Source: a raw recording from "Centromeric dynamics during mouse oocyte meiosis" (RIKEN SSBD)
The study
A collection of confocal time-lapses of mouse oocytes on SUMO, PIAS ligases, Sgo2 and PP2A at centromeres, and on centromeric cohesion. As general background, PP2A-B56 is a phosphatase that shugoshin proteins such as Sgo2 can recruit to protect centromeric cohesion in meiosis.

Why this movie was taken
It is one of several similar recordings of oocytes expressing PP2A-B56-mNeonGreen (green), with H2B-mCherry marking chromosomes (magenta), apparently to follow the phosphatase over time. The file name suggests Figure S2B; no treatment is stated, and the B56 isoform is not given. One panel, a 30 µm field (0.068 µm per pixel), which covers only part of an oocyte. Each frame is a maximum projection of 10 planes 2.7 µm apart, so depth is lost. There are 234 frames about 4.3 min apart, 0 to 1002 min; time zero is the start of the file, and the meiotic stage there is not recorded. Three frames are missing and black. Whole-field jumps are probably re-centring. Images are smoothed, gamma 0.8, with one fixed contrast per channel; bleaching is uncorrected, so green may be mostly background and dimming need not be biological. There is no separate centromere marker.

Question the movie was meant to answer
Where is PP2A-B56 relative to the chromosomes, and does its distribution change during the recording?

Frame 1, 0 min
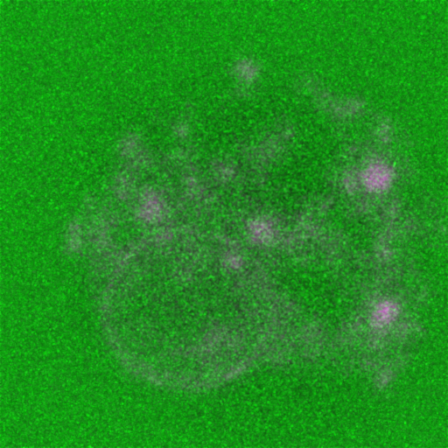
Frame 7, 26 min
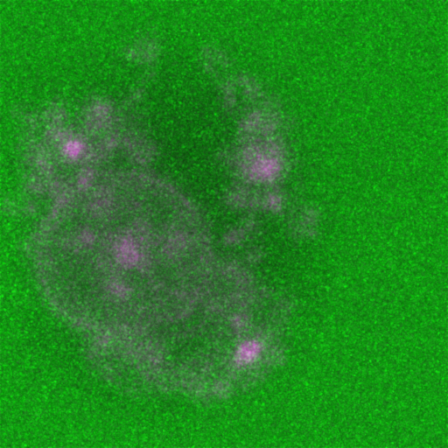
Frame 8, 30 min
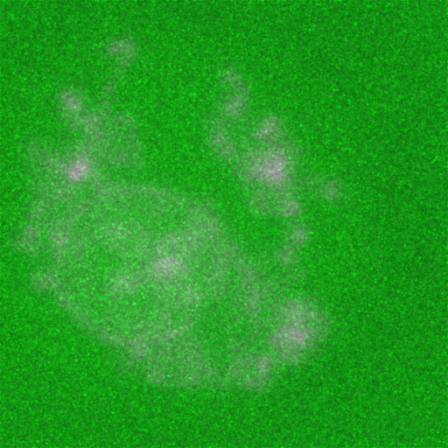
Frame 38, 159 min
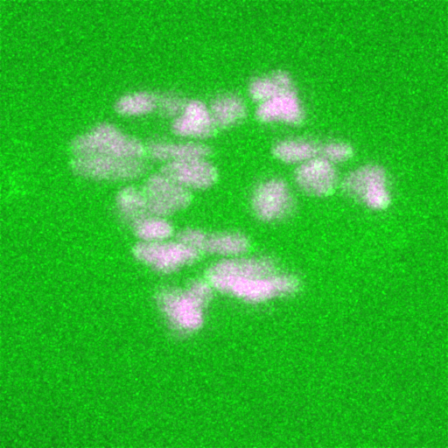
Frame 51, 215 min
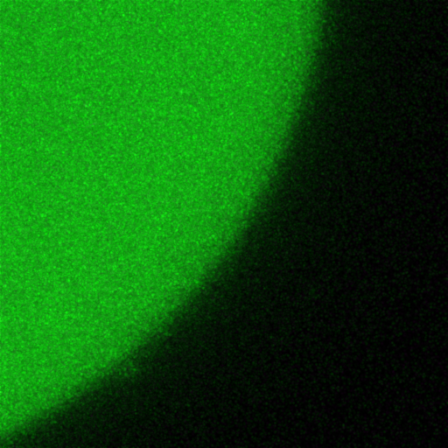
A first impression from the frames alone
PP2A-B56 transiently overshoots the cytoplasm in the former nuclear space. Seen: the nuclear interior goes from dimmer than the cytoplasm at 26 min to filled at 30 min. My frame-by-frame notes record about 1.5 times cytoplasm over a sharply rounded, nucleus-sized region at 34 min, 1.2 times at 39 min and 1.1 times by 52 min. Simple mixing through a broken envelope should stop at equality. Inference: the space may lack organelles and so hold more soluble protein, or PP2A-B56 may briefly bind nucleoplasmic or nucleolar material or a remnant envelope matrix. If it binds, phosphatase would be concentrated around chromosomes just as they begin to condense. The background does not mention this phase.

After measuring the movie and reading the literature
Phosphatase briefly floods the opening egg nucleus
As the nucleus of a mouse egg cell opened for division, tagged PP2A-B56 phosphatase briefly filled the whole nuclear space above the level of the cytoplasm in 3 of 4 cells filmed, and in 2 of those 3 it lit up the nucleolus a few minutes earlier.

The tests that would decide the cause are missing: no inert tracer, envelope or organelle marker, single planes, or sampling faster than 4.3 min. What follows separates what is seen from what is guessed.

Seen in 3 of 4 oocytes: as the nucleus opens, PP2A-B56-mNeonGreen changes from excluded to enriched. In the main movie nucleoplasm reads about three quarters of cytoplasm before breakdown, 1.10 at 30 min, and 1.41 at 34 min in a smooth 23 um disc, then 1.23 and a lasting 1.10-1.12 around the condensing chromosomes. Cytoplasm does not change. L14 and L3 show the same disc at other frames, so a focus or brightness glitch is very unlikely. L12 has abnormal chromatin and shows no nucleus-sized disc. The first reader's observation is right, except that a weak excess persists.

Maximum projection keeps the brightest plane and may alter the size of these ratios, but it should not turn a dark nucleus into a bright one while the cytoplasm is steady. Clipping in the other three movies forbids ratios there.

Passing equality has a published explanation. In worm oocytes soluble tubulin and an inert GFP tetramer overshoot in the nuclear volume at breakdown, attributed to organelles occupying cytoplasmic space; 1.2- to 2-fold values are reported across worms and flies (PMC11222656). A diffuse 1.4-fold excess in mouse is most simply another case, though there the excess lasts to metaphase and here it drops within one frame. Import just before rupture remains possible: at the peak the edge is sharp and the chromatin ring round the nucleolus is whole.

Less expected is the order of filling. In 2 of 4 oocytes (L14, L3) a nucleolus-sized disc lights up alone one frame before the nucleus; nucleoplasm was below cytoplasm in L3 and about level in L14. In the main movie nucleolus and nucleoplasm rise together, and the nucleolus leads by only 11-13%. Histone signal in the nucleolar area barely changed when green jumped, so bleed-through from red is not the cause. A review of fixed mouse oocytes says that tubulin, actin and intermediate filaments enter the leaky nucleus but not this chromatin-ringed interior (PMC11503394). Fixation and antibody access could account for that contrast, and so could the tag or the optics of the nucleolus.

Nucleolar affinity is therefore suggested, not shown, in three oocytes of one recording day; binding throughout the nucleus is not supported. Function is untested and the B56 isoform unknown. A faint rise in red nucleoplasm alongside green is unexplained and could favour a non-specific cause. The source paper was not found. The overshoot is a new case of a known kind; nucleolus-first filling was not found in a short search.

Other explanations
1. Regulated nuclear import just before rupture, with exit at rupture (about 15%). For: sharp boundary and intact nucleolar ring at the peak. Against: nothing measured; 4.3-min sampling and no envelope marker, so rupture cannot be timed.
2. Specific binding through the nucleus, perhaps to NLB material dispersing as the NLB shrinks (about 15%). For: NLB lights first in 2 of 4, and its rim fits smaller at the overshoot (main 5.3 to 4.1 um; L14 6.5 to 5.5). Against: ring fits are not monotonic (L14 frame 3, 5.7 um; L3 only 5.5 to 5.3), signal is uniform with no texture, and the NLB is roughly a tenth of nuclear volume.
3. Focus, brightness or projection artefact for the overshoot (under 5%): cytoplasm steady, repeats at different frames (9, 5, 7). Maximum projection can alter the ratio's size, since the brightest plane is kept, but should not turn a dark nucleus into a bright disc.
4. Red-to-green bleed-through (under 3%): NLB green was lowest before entry, and NLB red barely changed when green jumped.
5. NLB signal from any mNeonGreen protein, or from optical conditions inside the NLB (about 30% for the nucleolus part): an inert mNeonGreen control is missing. A faint red rise accompanies green in nucleoplasm (main 0.042 to 0.051; L14 0.009 to 0.018; L3 0.006 to 0.015), from green bleed-through, H2B haze or a second soluble protein behaving alike; if the last, it would favour a non-specific cause.

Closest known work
Nearest, PMC11222656 (opened): C. elegans oocytes; soluble tubulin and an inert 128-kDa GFP tetramer overshoot in the nuclear volume at breakdown, 1.2-fold for tubulin in nocodazole; cites 1.5-2-fold in flies and worm embryos, and dextran. Same: overshoot past equality in nucleus-shaped space. Differs: species, protein, and there it lasts to metaphase. Left as new: the mouse oocyte and PP2A-B56 case, and the order of filling (2 of 4).
PMC11503394 (opened): review of fixed mouse oocytes; when the nucleus becomes permeable, tubulin, actin and intermediate filaments enter but the karyosphere (chromatin-ringed nucleolus) interior stays empty, attributed to a heterochromatin barrier. Here PP2A-B56 does appear in that interior. Antibody access may explain part of the contrast.
PMC6398977 (opened at keywords): B56 isoforms differ in location; no nucleolar match.
PMC12357305 (opened at keywords): PP2A-B56 review; no nucleolar finding in oocytes in the passages shown.
PMC7072534 (opened): no match for germinal vesicle, nuclear envelope or nucleolus.
PMC12495482 (abstract only): ER exclusion from the worm meiotic spindle.

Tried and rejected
Ratios from L14, L3 and L12: rejected because the display clips cytoplasm near zero; rank order only. Red channel as an internal tracer: red rises slightly with green at the nuclear edge, but bleed-through and H2B haze cannot be excluded. L12 as a fourth replicate: rejected, chromatin abnormal, no nucleus-sized disc. Automatic mask for L3 frame 5 failed (solidity 0.45), not used. Cyclin B1 import as a precedent: one search found no paper that tests it. The last search was refused, limit reached. My first draft said nucleoplasm was at or below cytoplasm in both nucleolus-first frames; that holds for L3 only, L14 displays 1.18.

